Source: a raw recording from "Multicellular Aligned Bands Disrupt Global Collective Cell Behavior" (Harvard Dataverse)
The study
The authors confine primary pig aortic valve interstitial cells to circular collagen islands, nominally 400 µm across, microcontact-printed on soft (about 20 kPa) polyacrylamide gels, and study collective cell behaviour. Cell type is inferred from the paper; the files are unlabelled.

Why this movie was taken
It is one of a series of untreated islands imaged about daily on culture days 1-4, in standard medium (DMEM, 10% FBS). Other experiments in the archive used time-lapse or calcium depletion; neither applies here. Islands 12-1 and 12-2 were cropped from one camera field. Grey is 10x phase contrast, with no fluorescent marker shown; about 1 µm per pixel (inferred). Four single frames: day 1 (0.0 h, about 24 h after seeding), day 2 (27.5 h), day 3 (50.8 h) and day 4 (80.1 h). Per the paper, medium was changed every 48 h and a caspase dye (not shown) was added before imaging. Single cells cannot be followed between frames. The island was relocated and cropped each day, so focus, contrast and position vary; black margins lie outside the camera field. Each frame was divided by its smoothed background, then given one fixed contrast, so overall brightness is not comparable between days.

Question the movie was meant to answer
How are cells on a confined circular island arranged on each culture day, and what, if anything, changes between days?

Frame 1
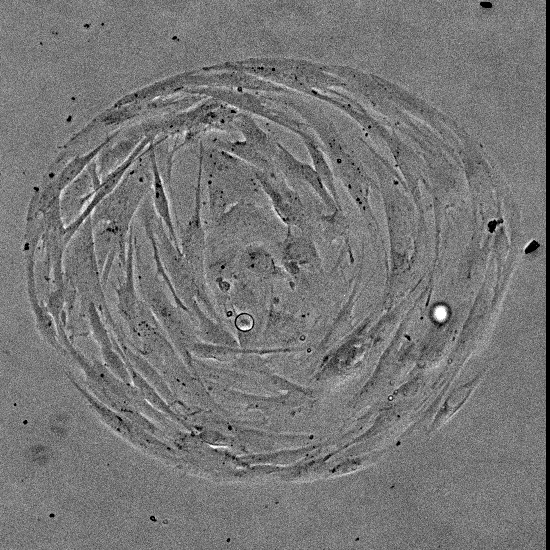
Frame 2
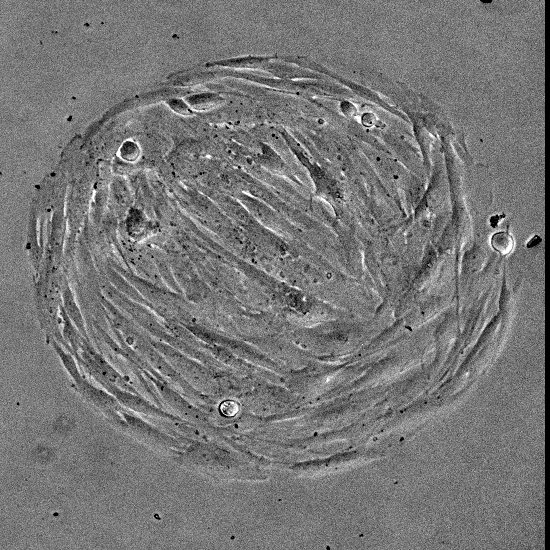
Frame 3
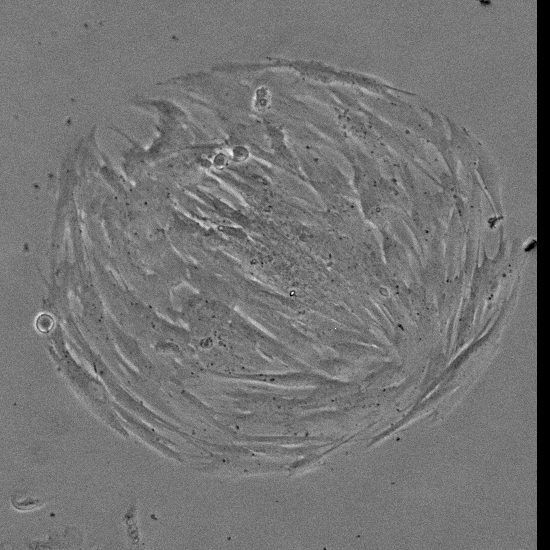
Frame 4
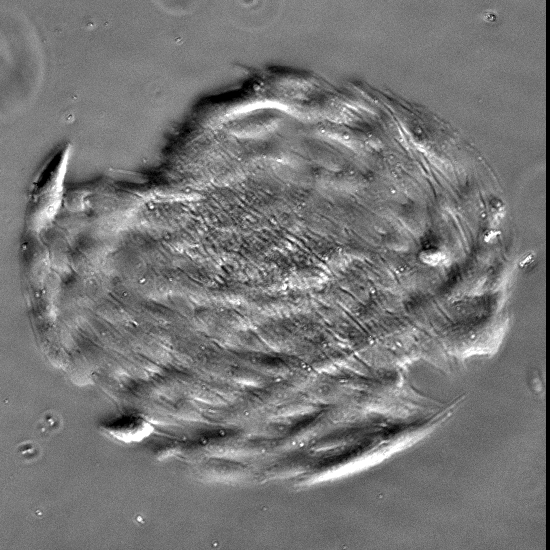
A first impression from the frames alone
A half-integer orientation defect lies nearer the rim before the rim breaks beside it. Central cells meet rim cells in a half-turn of orientation on day 2. On day 3 a similar fan, with a flat, poorly outlined core, is closer to the rim, and on day 4 the gap reaches in to about that place. Half-integer defects can concentrate stress and change local cell density in active nematic layers. This raises the possibility that a defect marks the failure site a day ahead. With daily frames, the identity of the defect between days is assumed.

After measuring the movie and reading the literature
Cell islands break open where alignment swirls end
On three measurable round islands of heart-valve cells, six of seven counted rim breaks opened within about 25 degrees of a spot where the central band of lined-up cells meets the cells circling the edge, but the direction of the band marks the break sites just as well, so the spot is not shown to cause the break.

The coincidence is real; the cause is untested. No force, stress, density or hourly data exist here, no island without defects was available, and a break caused by the defect cannot be told from one caused by the band that ends there.

What is seen: on day 2 the island has a central band of parallel cells inside a ring of circling cells. Where the lower-right end of the band meets the ring, orientation makes a half turn; a winding count finds a +1/2 defect at three smoothing scales. It sits at 0.38 of the rim radius on day 2 and 0.62-0.69 on day 3. On day 4 the rim is open there, with the gap tip 10-22 px from the carried day-3 core. That the two daily cores are one defect is inferred. The opposite end of the band, which the first reader missed, has its own day-2 defect, and the larger upper-left gap opens there from day 3.

On three measurable islands, 6 of 7 counted gaps lie within 25 deg of a day-2 defect; random rotation gives p about 0.006 with all seven. Island 1-2 agrees by eye only. Gap centres were read unblinded, and small rim irregularities were not counted.

Against the defect reading: the seventh gap is 88 deg from any defect. The day-2 band axis predicts the six gaps as well (10.0 against 11.5 deg; each nearer in 3 of 6). The 10-1 right gap is 31 deg from its day-3 defect. The lower day-1 core in 12-2 was 45-56 deg from the later gap, and the upper defect in 1-2 did not move steadily outward. For it: the 12-2 upper-left gap fits the defect better than the axis, and holes in 10-1 open beside its day-3 defect.

The best reading, inferred, is that the band shortens along its axis and pulls the rim off at its poles; 25-2 ends as a dumbbell shortened along that axis, and fibroblast sheets contract most along their alignment.

Two +1/2 defects are expected in a disc of spindle cells, with an energy minimum at radius 0.669, so the day-3 position needs no special cause. Defect-triggered holes are described for epithelial layers and simulations. What may be new is the day-ahead coincidence on contractile valve-cell islands, but the source paper, whose title concerns aligned bands, could not be opened.

These are single phase frames, so projection or averaging cannot have made the gaps; daily sampling hides their timing, and day-4 relief made day-4 defects unusable.

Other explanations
1. The defect core itself concentrates stress or depletes cells and nucleates failure. For: gap tip 10-22 px from the carried day-3 core in 12-2, holes beside the defect in 10-1. Against: confounded with the band pole; axis predicts equally well; 10-1 rim gap 31 deg from its day-3 defect. Not testable here. About 0.2.
2. A weak or poorly printed rim sector both shapes the alignment and fails. For: 10-1 has debris at its left gap position from day 1. Against: paired, near-opposite breaks on several islands; the 12-2 rim was continuous at both sites on day 2. About 0.07.
3. Chance or selection of gaps. For: three islands, unblinded centres, small irregularities not counted, one stray gap. Against: p about 0.002-0.006. About 0.08.
4. Artefact. The frames are single phase images, not projections or averages. Background division and fixed contrast cannot make the bare gel seen in the gaps, and debris registration limits crop shifts in 12-2 to about 10 px. Focus and relief do spoil day-4 orientation, so day-4 defects were not used. Daily sampling hides when the rim broke. About 0.02.
5. The day-2 and day-3 defects are unrelated. Same half, same charge and a continuous band make persistence likely, but it is inferred; the day-3 to day-4 coincidence would remain.

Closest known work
Nearest opened: PMC8767198 (opened), reviewing Duclos et al.: spindle cells in a disc carry two +1/2 defects, energy minimum at radius 5^-1/4 (about 0.669). Same: the defect pair and the day-3 position in 12-2. Differs: no breakage.
PMC13469578 (opened at passages): simulation in which defects concentrate stress and trigger holes at low friction; its abstract says MDCK layers on soft substrates do this. Same: defects linked to loss of confluence. Differs: epithelial, extensile, holes rather than rim breaks.
PMC13274700 (opened at passages): fibroblast sheets contract most along the director when detached. Same: supports axial contraction. Differs: no break sites.
PMC8478414 (abstract only): confined fibroblasts become radial at the boundary; rigid substrate, no failure.
PMC7614076 (Sonam et al., not available). PMC10334361 (source, could not be opened).
Left as possibly new: the day-ahead coincidence of defect or band-pole sites with rim breaks on valve-cell islands, unless the unread source paper has it.

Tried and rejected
Footprint masks were too loose to show narrow gaps. Automatic edge radius worked for 12-2 (days 2-4) and 25-2, gave false gaps on 12-2 day 1, found only one gap in 10-1, and failed in 1-2. Day-4 defects in 12-2 (15 and 189 deg) were rejected because out-of-focus relief dominates; counts in 25-2 and 1-2 on days 3-4 contain spurious points on bare gel or the fold. Registration on 25-2 day 4 was not used. Island 12-1 was not available. Source paper, preprint and Sonam et al. could not be opened. Tests that could not be run: stress or traction maps, hourly tracking, a blinded gap scoring, and islands without defects.

